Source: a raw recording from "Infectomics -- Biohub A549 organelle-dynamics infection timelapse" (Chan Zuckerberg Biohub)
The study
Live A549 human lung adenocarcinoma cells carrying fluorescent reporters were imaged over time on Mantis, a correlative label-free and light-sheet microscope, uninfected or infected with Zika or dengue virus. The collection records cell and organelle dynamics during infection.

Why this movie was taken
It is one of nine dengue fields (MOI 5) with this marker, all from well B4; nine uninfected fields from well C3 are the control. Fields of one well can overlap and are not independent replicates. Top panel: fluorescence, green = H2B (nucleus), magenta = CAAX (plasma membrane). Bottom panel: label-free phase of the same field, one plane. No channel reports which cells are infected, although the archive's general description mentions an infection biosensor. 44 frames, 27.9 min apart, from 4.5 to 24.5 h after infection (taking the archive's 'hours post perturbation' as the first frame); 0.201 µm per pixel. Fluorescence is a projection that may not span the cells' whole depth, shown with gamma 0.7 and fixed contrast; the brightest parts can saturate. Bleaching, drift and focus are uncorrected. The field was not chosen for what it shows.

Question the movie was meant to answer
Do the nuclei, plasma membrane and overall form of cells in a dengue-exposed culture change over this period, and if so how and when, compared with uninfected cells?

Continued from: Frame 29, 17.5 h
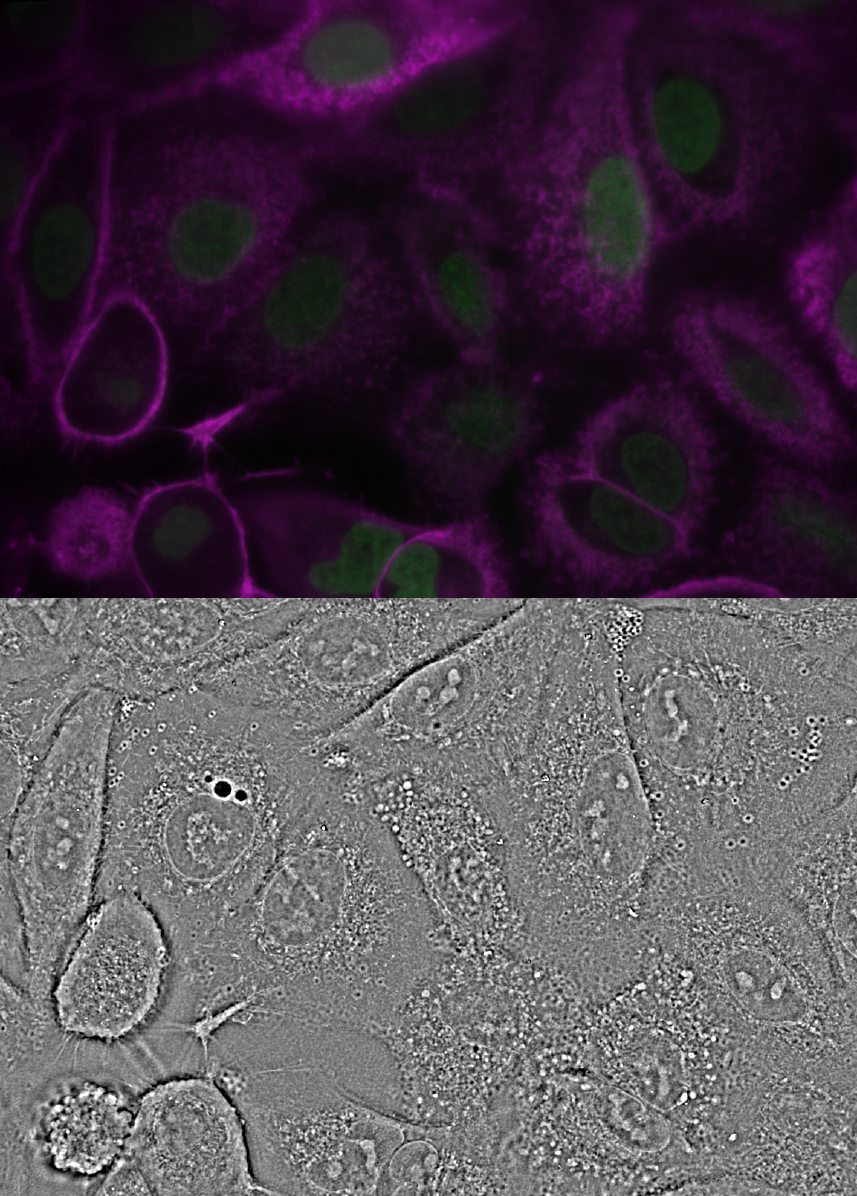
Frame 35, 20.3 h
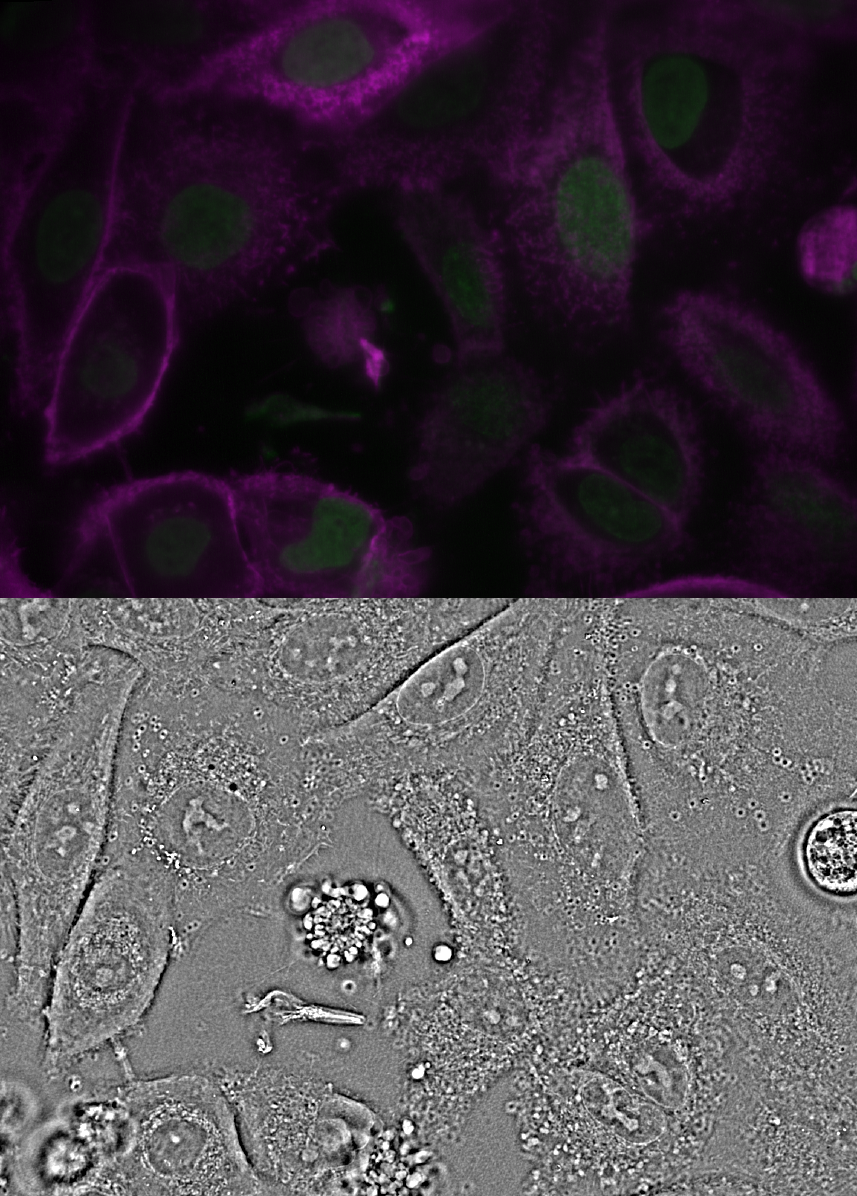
Cell death is now spreading through the layer, with three more cells joining the first. At the far-right edge, a cell blebs by 18.0 h, then becomes a smooth, swollen sphere by 19.8 h, probably secondary necrosis as its membrane fails. The cell left of the upper central daughter is flat with an intact nucleus at 18.9 h but a blebbed ball by 19.4 h, leaving bare substrate that neighbours have not yet filled. The bright CAAX remnant moves with it, so it was probably attached to that cell, not only to the substrate as I suggested. At the bottom, another cell blebs from 19.4 h and its H2B turns patchy at 19.8 h before fading, consistent with apoptotic chromatin collapse; its lobed neighbour stays intact.

Meanwhile both recent daughters respread, the upper mainly by 18.5 h. Three uninfected fields show no comparable run of collapses by this time, while two other fields of the dengue well do, so the deaths belong to this well and not simply to illumination. Apoptosis of infected cells is the likeliest reading, but infection is unmarked, and this is early: in another study of A549 cells, dengue-induced death became prominent only around 48 h (PMC3817122).

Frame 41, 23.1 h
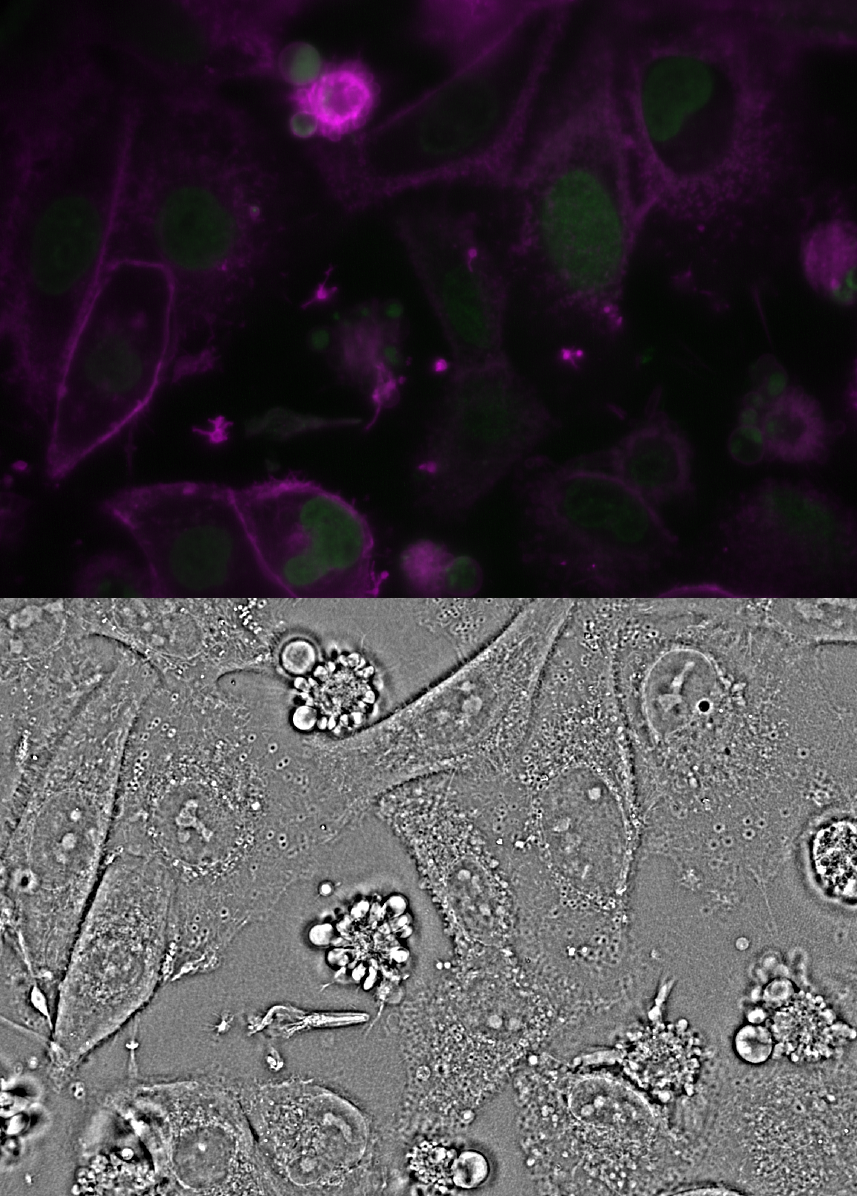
Cell death keeps spreading, with three more cells clearly collapsing and a fourth contracting. The CAAX-rich cell at the top is flat at 20.3 h, but by 20.8 h is a blebbed ball trailing retraction fibres. By 21.7 h a large smooth bleb carries diffuse H2B signal, suggesting that nuclear material escapes as the dying cell breaks down. A cell at the lower-left edge, flat between its neighbours at 22.2 h, is a blebbed ball by 22.6 h. At lower right, one of two cells with apposed nuclei contracts and blebs by 22.6 h but keeps a single, smaller nucleus while its partner stays flat; their right neighbour collapses by 23.1 h, with H2B split among several bodies. The speed of the full collapses fits apoptosis, with caspase-activated actomyosin probably driving contraction.

The dying bottom cell shows patchy chromatin again at 21.2 h, so the fading I noted was partly focal. CAAX-bright fragments appear in the gap by 22.2 h and shift between frames, probably shed membrane.

The granule-ring cell survives, but its nucleus is pressed into a flat to concave side by about 21.7 h beside the enlarging CAAX-poor zone. Other survivors keep intact interphase nuclei, and much vacated substrate stays open. Infected cells may be dying one after another, but signals from dying neighbours remain possible.

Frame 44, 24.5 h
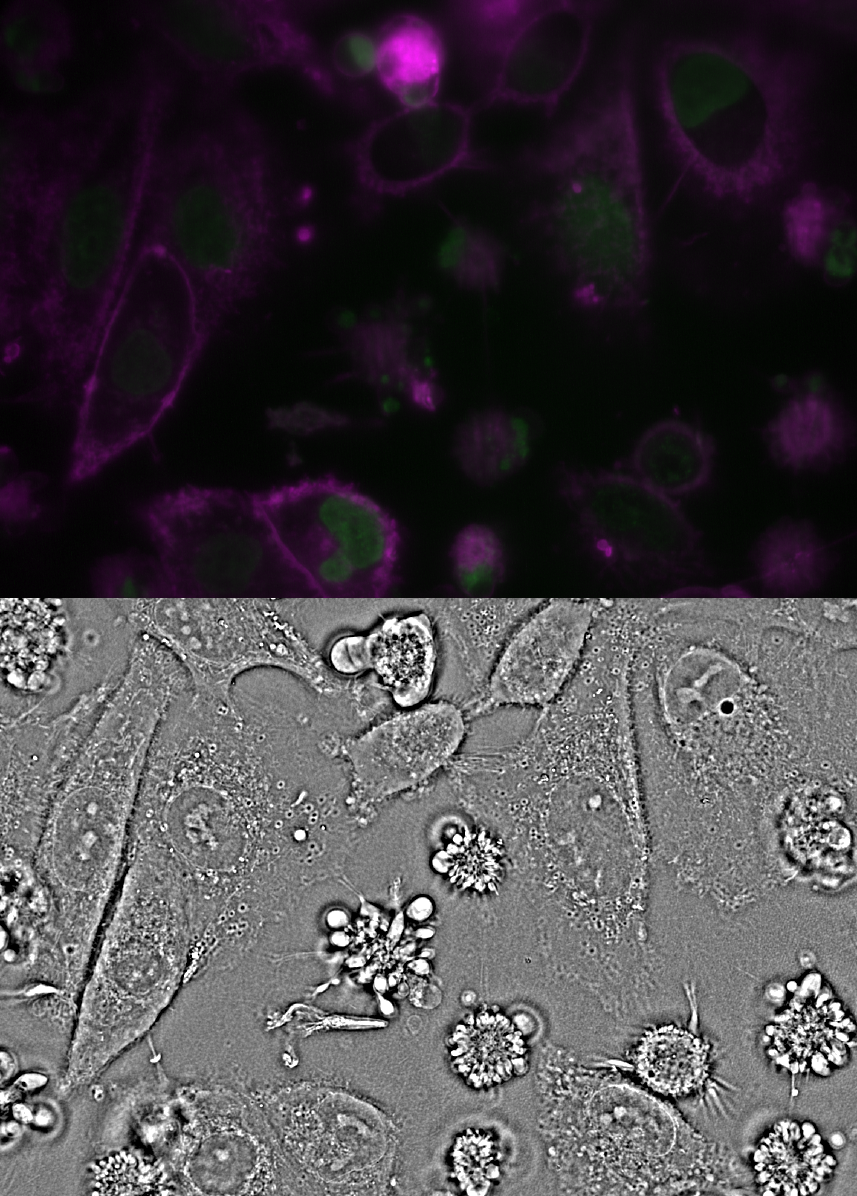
Death and division now run side by side. Four more flat cells collapse into blebbed bodies: the two adjoining central cells and one at the upper-left edge by 23.6 h, then the lower-right corner cell by 24.0 h. The central pair, daughters of the first division and both flat at 23.1 h, go within the same interval; they leave faint CAAX fibres on bare substrate and H2B displaced in patches, which fits apoptotic contraction and chromatin breakdown.

The elongated cell beneath the top dying cell instead divides. It rounds without blebs around a narrow plate of condensed H2B at 23.6 h, consistent with metaphase, becomes two joined bodies each with its own H2B mass by 24.0 h, and both start flattening by 24.5 h, still linked by a narrow bridge. Chromosomes therefore condense and segregate on a normal timescale even amid the deaths.

The top dying cell's blebs merge into smooth swellings, suggesting membrane failure. The contracted partner of the apposed pair stays rounded, with its H2B gathered into clumps arranged in a ring. Because it contracted while its nucleus was still unbroken, slow apoptosis with chromatin condensation is more likely than a stalled mitosis, but neither is excluded.

Survivors stay flat with recognisable nuclei. The death wave fits an effect of infection, but attribution to individual cells needs an infection marker.

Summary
These A549 cells hold a flat sheet by balancing protrusion, adhesion and actomyosin tension, and they loosen that grip to divide. From 4.5 to about 16 h the layer crawls, opens and closes clefts, and keeps intact interphase nuclei except in dividing cells. The central cell condenses its chromatin at 6.8 h, rounds by 7.3 h and has two nuclei by 7.8 h. The cell with large round nucleoli divides at 15.7–16.1 h, and a third cell shows a chromosome plate at 23.6 h and two separated H2B masses at 24.0 h.

The first death appears at 17.1 h, when a flat cell becomes a blebbed ball within one interval. Three more cells follow by 19.8 h, including one that swells into a smooth sphere, and the wave continues to 24.0 h. At 24.5 h about a dozen blebbed or swollen bodies lie on largely bare substrate that survivors have not refilled. Rapid contraction, blebbing and patchy H2B suggest apoptosis, sometimes followed by membrane failure. Surviving cells remain spread with recognisable nuclei.

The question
Overall form clearly changes: the nearly continuous layer at 4.5–11.9 h becomes a sparse one through abrupt single-cell collapses from 17.1 h. Blebbed or rounded bodies cover essentially none of the field at 15.2 h, about 4% at 20.8 h and 12% at 24.5 h. Three uninfected fields show no such wave (at most about 2%, mostly raised or dividing cells), while two other fields of the dengue well lose cells in the same way, starting by about 13 and 17.5 h. Plasma membrane changes mainly follow ordinary motility or mitosis until dying cells bleb and shed CAAX-bright fragments. Nuclei mostly stay intact until death, when H2B becomes patchy or displaced. General H2B dimming follows the same early course in uninfected fields, so it is bleaching. The deaths are therefore associated with dengue exposure, and light dose alone is an unlikely cause. What remains open is whether the dying cells are the infected ones, and whether the two wells differ in anything else: each condition is one well. The onset is also early, since dengue-induced death in A549 cells became prominent around 48 h in another study (PMC3817122).

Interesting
1. Sister cells share fate. Both daughters of the first division are flat at 23.1 h and collapsing at 23.6 h, whereas both from the second are still spread at 24.5 h. Inherited viral load or apoptotic proteins could explain this, though neighbour effects could too. Confidence is low with two pairs, the second followed for less time. Test: lineage tracking with infection and caspase reporters.

2. The granule-ring cell's round nucleus lengthens and becomes eccentric by 14.7 h, then flat to concave on one side by about 21.7 h, beside a CAAX-poor zone with granular cytoplasm in phase. A mass of remodelled ER or other organelles might be pressing on it. An uninfected field also contains an indented nucleus, there beside a large vacuole, so this is not by itself a sign of virus. I am fairly sure of the shape, unsure of the cause. Test: ER marker, lamin and viral dsRNA or NS3 staining.

3. Mitosis still runs to completion while neighbours die: the third division separates its chromosomes within one interval at about 24 h. Either the dividing cells escaped infection or the infection does not block mitosis at this stage. Confidence in the division is high, in its meaning low. Test: an infection reporter in tracked mitotic cells, comparing division rates with uninfected fields.

